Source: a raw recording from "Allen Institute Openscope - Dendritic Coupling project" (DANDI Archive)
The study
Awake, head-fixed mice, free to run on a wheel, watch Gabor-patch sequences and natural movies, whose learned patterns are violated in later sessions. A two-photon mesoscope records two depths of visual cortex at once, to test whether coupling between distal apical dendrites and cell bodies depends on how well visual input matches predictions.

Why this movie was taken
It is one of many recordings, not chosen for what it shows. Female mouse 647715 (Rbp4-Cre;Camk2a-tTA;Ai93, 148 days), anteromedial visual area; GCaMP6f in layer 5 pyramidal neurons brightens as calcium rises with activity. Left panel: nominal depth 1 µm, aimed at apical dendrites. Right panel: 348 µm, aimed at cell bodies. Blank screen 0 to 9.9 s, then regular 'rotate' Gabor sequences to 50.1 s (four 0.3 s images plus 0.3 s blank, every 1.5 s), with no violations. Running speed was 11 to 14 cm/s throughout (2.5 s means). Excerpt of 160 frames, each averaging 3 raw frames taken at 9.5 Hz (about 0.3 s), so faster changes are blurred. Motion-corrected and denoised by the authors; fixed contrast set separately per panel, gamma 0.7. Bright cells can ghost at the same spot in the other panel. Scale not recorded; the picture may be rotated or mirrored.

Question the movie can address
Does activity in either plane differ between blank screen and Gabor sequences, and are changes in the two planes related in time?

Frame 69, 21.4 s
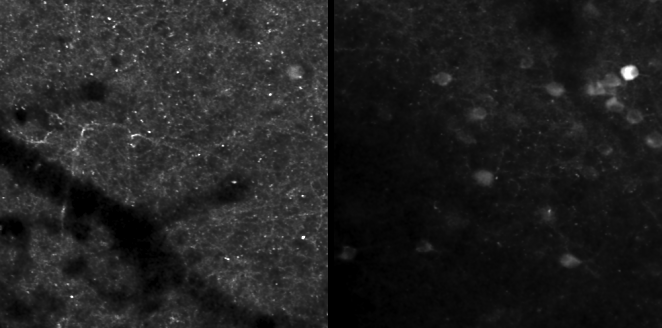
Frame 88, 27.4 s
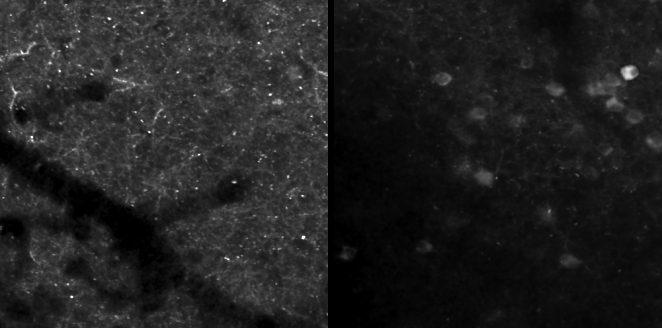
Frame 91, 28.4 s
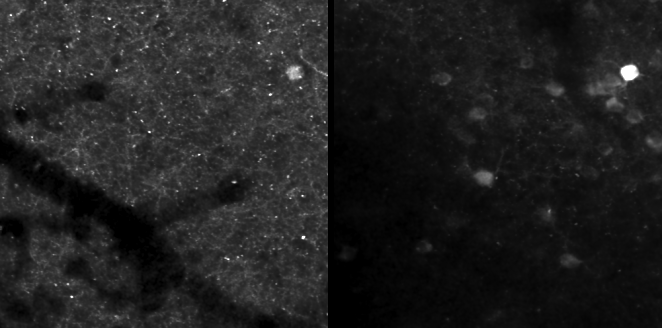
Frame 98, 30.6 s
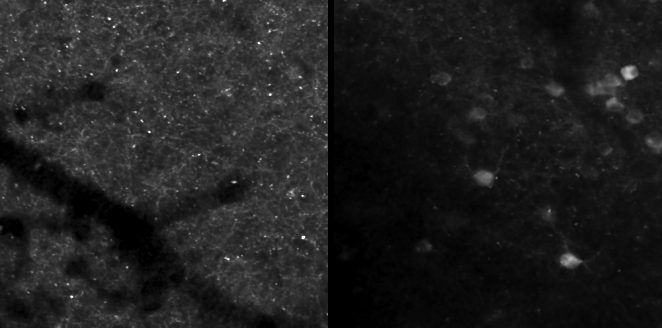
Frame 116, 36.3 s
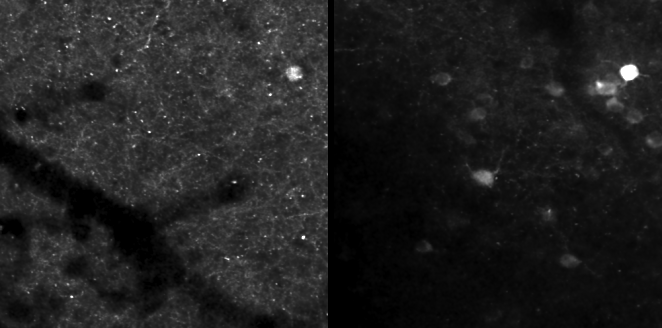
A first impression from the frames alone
An orphan arbor fires twice as a unit with no matching soma. Seen: the same separated segments lit and cleared together twice, about 21 s apart, and these were among the largest superficial events. No deep soma rose consistently. The central soma's small rise at 43.2 s came after the arbor and was absent the first time. Established: work cited in the notes found that almost all V1 tuft events are also seen in the soma. Inference: the parent probably lies outside or below the deep field. A tuft-restricted dendritic spike would be the more striking explanation but is not shown. Both events fell late in a sequence, at about 0.8-1.5 s, but two events cannot show phase locking.

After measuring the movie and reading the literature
"Orphan" dendritic tree has a possible deep trunk
A branched dendrite near the brain surface lit up as a whole twice with no visible cell body joining in, but a small spot in the deeper image flashed both times and at no other time in the clip, so the tree may simply belong to a neuron below the imaged layer; in a later recording the spot joined only one of two such events.

The decisive test cannot be run here: there is no z-stack, and only two arbor events in this clip. What follows is a reading of two events here and two more in one other recording.

The branched arbor beside the large vessel is a real dendritic tree that lit as a unit in 2 of 2 events (frames 69-71 and 136-138), with segment correlations of 0.90-0.97 and matching maps (r=0.83). There was no image shift and little saturation. None of 15 deep positions measured rose clearly both times. To that extent the first reader was right.

"Orphan" is not supported. A small deep-plane spot at (96,117) fires in both events and, above 5 sd, at no other time in the clip. It follows the arbor better than any other deep pixel (r=0.81 against a null maximum of 0.66). Only 0.33% of random two-event pairings do as well anywhere in the plane, although a looser test gives 4.2%. It is not a ghost of the superficial pixel above it. A compact spot with a short attached process suggests an apical trunk in cross-section, which would place the soma below the plane, as the reader guessed. Trunk identity is inferred.

Four days later the same segments fire at frames 49-50 and 82-83 of rec_15984550. The spot appears within 2 px of its predicted position at 82-83, where only 0.11% of plane positions are as high, but 5.7% of two-frame windows at that site are as high. It is absent at 49-50 (1.2 and 0.9 sd). There the spot also fires in other bouts, and left and right segments partly dissociate, which weakens the single-tuft reading. In rec_15984526 the arbor lit only in pieces and the spot was not clearly detected.

Tuft-wide events shared with the trunk are ordinary in V1 (PMC6974354, opened). What might be new is unequal coupling: spot amplitude differed about 3.5-fold while the arbor was equal, and one of four arbor events had no detected spot. Averaging three raw frames, the authors' denoising and slight axial motion could change the size of so small a spot; the short excerpt leaves too few events to judge. They are unlikely to create the branched arbor itself. A co-tuned neighbour's dendrite or two overlapping neurons remain possible. Which compartment leads is untested.

No paper for dandiset 000336 was found. The full session would settle much: every arbor event against this spot, then a downward z-stack trace.

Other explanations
(1) The spot is a dendrite of another, co-tuned cell, or a chance match, and the true trunk is unseen. For: it fires without top/right in rec_15984550, a neighbour's process appears to cross the site at frame 4, looser null 4.2%. Against: exclusive co-firing in the main clip. About 27%. 
(2) Tuft-dominated or tuft-restricted dendritic spike. For: spot amplitude differs about 3.5-fold at equal arbor amplitude; 1 of 4 arbor events has no detected spot, with deep-plane similarity unchanged (0.773/0.772, median 0.770). Against: a 2.5-px spot is sensitive to small axial motion, soma unseen, trunk identity inferred. About 10%. 
(3) Two neurons, left Y versus top/right (overlaps the others). For: in rec_15984550 left Y fires nearly alone at frame 61 (74 vs 11 and 5 sd) and top/right nearly alone at 82-83 (left Y at most 8 sd); this is the first reader's own refuting condition, partly met. Against: they fire together in 3 events over two sessions; nominal depth differs (1 vs 8 um). About 25%. 
(4) Motion, splice or crosstalk making the arbor flash: under 2%; no shift, thin distinct branches, no arbor-shaped source in the deep plane.

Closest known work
PMC6974354 (opened, passages), nearest. Same: L5 soma/trunk/tuft calcium imaging in awake mice; tuft-wide transients (sibling-branch r=0.92), almost all tuft events seen in proximal compartments, 3% branch-specific, few distal-only events. Differs: V1, identified traced cells, compartments 170 um apart; here AM, unidentified cell, planes nominally about 350 um apart. Left as new: only an anecdotal example in AM of unequal spot-to-arbor ratio. 
PMC10192216 and PMC10860604 (opened, passages): same stimulus family, no same-neuron pairing. 
PMC7001879 (not opened, abstract only): tuft-wide dendritic spikes in barrel cortex. 
Beaulieu-Laroche 2019: known only through citation in PMC6974354 and PMC10860604.

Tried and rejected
Soma test: 0 of 15 rose clearly in both events; (172,258) rose in event 1 only. Pixelwise min-z was borderline at first and 4.2% in the later version. The correlation test on other superficial branches rarely beat its circular-shift null: weak for one-off events. Shifted partners of the two fainter spots do not recur clearly in rec_15984550: at 82-83 (159,99) is 0.8 sd and (240,35) 2.6 sd. A deep pixel at (154,99) there correlates (0.78) but sits under the bright superficial top segment, so probably a ghost. Candidate parent (86,208) in rec_15984550 fires at 82 but not 49-50. Upper-left soma there peaks two frames before the frame-61 spot, rises at 84-85 after the 82-83 event, and is silent at 50. Saturation, XY drift and same-pixel ghosting rejected. Global superficial brightness was raised at frames 136-137 (3.3, 5.6 sd), so event 2 was not confined to this arbor. Phase: onsets of four arbor events (frame times) fall about 0.73-1.15 s into the 1.5 s sequence; a hand estimate of post hoc clustering is about p=0.09, so no phase claim.

